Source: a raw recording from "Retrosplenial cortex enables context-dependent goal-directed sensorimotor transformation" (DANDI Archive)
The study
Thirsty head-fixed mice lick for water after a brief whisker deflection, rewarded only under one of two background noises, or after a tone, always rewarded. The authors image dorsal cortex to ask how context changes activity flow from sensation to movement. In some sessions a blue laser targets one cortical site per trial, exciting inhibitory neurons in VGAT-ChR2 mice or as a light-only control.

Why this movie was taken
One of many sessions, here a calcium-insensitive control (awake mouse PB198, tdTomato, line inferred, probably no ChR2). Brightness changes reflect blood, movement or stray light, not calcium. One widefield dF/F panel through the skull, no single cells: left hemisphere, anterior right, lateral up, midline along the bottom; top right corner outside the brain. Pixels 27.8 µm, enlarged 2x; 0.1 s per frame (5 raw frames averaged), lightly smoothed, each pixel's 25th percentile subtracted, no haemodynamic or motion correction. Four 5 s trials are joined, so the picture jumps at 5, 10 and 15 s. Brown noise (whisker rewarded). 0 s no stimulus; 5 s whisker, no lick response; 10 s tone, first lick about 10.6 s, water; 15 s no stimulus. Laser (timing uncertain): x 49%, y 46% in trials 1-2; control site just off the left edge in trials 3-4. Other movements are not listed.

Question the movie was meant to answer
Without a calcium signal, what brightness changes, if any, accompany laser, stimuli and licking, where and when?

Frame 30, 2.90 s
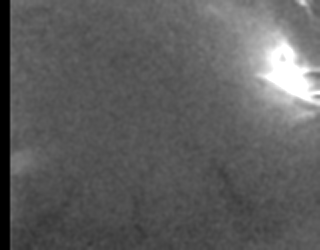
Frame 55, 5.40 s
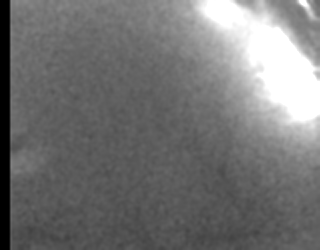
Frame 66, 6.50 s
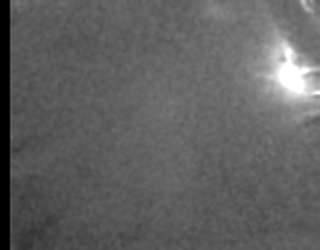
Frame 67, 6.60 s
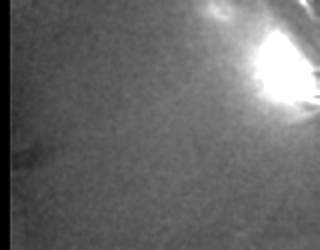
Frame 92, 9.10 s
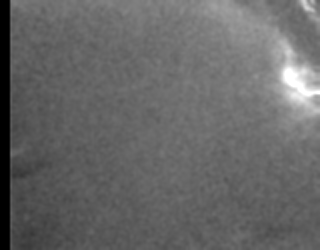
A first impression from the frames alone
Vessel lines may flip between dark and bright because stray light is divided by a dim vessel baseline, not because blood or position changes. Frames: the anteromedial vessel is dark at 2.9 and 9.9 s, when medial cortex is dim and the front glows. It is bright at 10.1, 18.7 and 19.9 s, when the posterior-medial corner and midline glow. It has no clear partner line of opposite sign. Established: vessels are dark in raw fluorescence, so the same added or lost haze gives a larger dF/F change there than in neighbouring cortex. Inference: this one mechanism gives the sign, the 0.1 s speed and the missing partner line without tilt or sideways movement, which the notes favoured. In a calcium session such lines could be misread as vascular or venous responses. One difficulty is 12.5-13.0 s, when the lines are bright although nearby medial cortex is relatively dim.

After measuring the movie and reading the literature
Vessel lines flip from light and probably blood
In mice whose brain glow cannot report nerve activity, surface veins switch between dark and bright only partly in step with passing haze; in one mouse their longest bright spell followed licking and a darkening of nearby cortex, as a blood response would, in 2 of 2 lick events and 0 of 5 windows without licks.

These mice carry a calcium-insensitive red protein, so nothing here is neural firing seen directly. The first reader proposed that vessel lines turn dark or bright only because haze is divided by a dimmer baseline. The two tests that would settle this, undivided delta-F and raw vessel positions, cannot be run on these files.

The flips are real. Four vessel segments, three of them strongly correlated, dim at 2.9 and 9.9 s and brighten at 10.1, 12-15 and 18.7 s, with about twice the variation of sham lines. They form a tree running to the midline, and similar flips occur in 3 of 5 other movies. Most spells have no opposite partner line, but around 10.4-10.9 s some lines are displaced sideways.

The proposed mechanism has partial support. Contrast follows local haze frame by frame, with a slope that repeats within a mouse: 0.073 and 0.079 in PB198, 0.186 and 0.189 in PB195. The authors do divide by each pixel's 5th percentile. However, the slope beats every sham line in only one of four movies, and one of four vessel segments here shows none.

It is not sufficient. Haze explains 18% of contrast variance here and 13-47% in the other three movies. The strongest haze, at 10-11 s, comes with weak or negative contrast, while the sustained bright lines come later under modest haze. The first reader had noted this difficulty at 12.5-13 s.

That late spell looks like blood in this mouse. In 2 of 2 lick events a fronto-medial patch darkened, and the veins peaked 0.5-0.7 s after it; none of 5 windows without licks had a rise as large. One of the two events was recorded without laser or splices. More haemoglobin in tissue, then emptier or better oxygenated draining veins, would do this; that step is inference. The pattern does not generalise. In PB195 the order held in 1 of 3 lick events, and large vein rises also occurred in 3 of 5 windows without licks; other movements are not listed. Part of the spell in movie 363 ended within about half a second as haze fell, so light or posture adds to it. Focus change is not excluded.

Large midline draining veins are known to lose haemoglobin at running onset, and blood signals in GFP controls are well documented. The source paper analyses the first 120 ms and, in the passages searched, does not discuss these lines. The sensible conclusion is a mixture of a known kind of blood effect and a plausible division artefact. The warning for calcium sessions stands; the claim that blood is not involved does not.

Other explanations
1. First reader's single mechanism, haze divided by dim F0 only (about 20%). For: fast coupling, k repeats within each mouse. Against: 53-87% of contrast variance left even with the slope free; the posterior vessel gives +0.31% at 4.1% haze and -0.01% at 3.2%, though lateral shift lowers the latter. It could survive if tissue darkening hides added light, but that darkening itself needs a blood or light change.
2. Lateral movement (about 5% as main cause, real contributor). For: off-centre lines at 10.4-10.9 s; gradient terms exceed sham in 363 (0.074 against 0.037 and 0.073 against 0.050). Against: most spells are centred and single-signed. Raw centre-line registration could not be run.
3. Focus or axial movement (about 10%). For: fast posture-linked steps. Against: no opposite side lobes; a broad patch darkens too. Testing it on two small specks in 363 was uninformative: they hardly exceed noise in most frames (r with contrast -0.04 and 0.05). Not excluded.
4. Fast venous volume change from straining. Would also give haze-locked flips; cannot be separated from (b) without raw F or reflectance.
5. Laser. Not needed: the PB198 spell recurs in 363, recorded without laser.
Processing: the per-pixel 25th-percentile subtraction is constant in time and cannot create flips; splices can fake steps at 5, 10 and 15 s only; averaging blurs fast movement; clipping affects the front and posterior corner. Division by F0 is itself mechanism (b).

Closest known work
PMC11931294 (passages read), nearest: locomotion evokes an early total-haemoglobin decrease in large midline veins draining to the sagittal sinus before the increase in cortical vessels. Same: midline draining veins with a behaviour-linked change opposite in sign to tissue. Differs: reflectance spectroscopy, running; here red fluorescence and licking, and in PB198 the vein change follows tissue darkening. The two PB195 events with veins first fit the published order better. Left as new: only the appearance of this in calcium-free red fluorescence, mixed with haze.
PMC12119086 (passages read): GFP controls show behaviour-locked blood signals in two-photon and widefield imaging; brain movement and stray light are named as rivals. The passages read do not treat vein sign flips or division by F0.
PMC11177117 (passages read): red-and-green widefield system measuring haemoglobin; method only.
PMC13313688 (source, Methods read): defines the dF/F used.
That division by a dim F0 magnifies added light is arithmetic.

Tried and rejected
Could not be run: undivided delta-F and raw vessel registration, the two tests the finding asks for, because F0 and raw frames are absent. PCA of high-passed frames gave two vessel components with different time courses and prompted the two-source model. The 18.7 s event map against the slow map: r=0.24, shams up to 0.09 in size; same lines but noisy. Gradient-template displacement: in the main movie the y coefficient is close to sham (0.139 against 0.118), so pixel shifts are not trusted. A first marker in 363 failed because it sat at a clipped edge; two real specks were too faint. Lag analysis across spliced trials is not trusted. A lick-locked order common to both mice was tested and failed, 3 of 5.

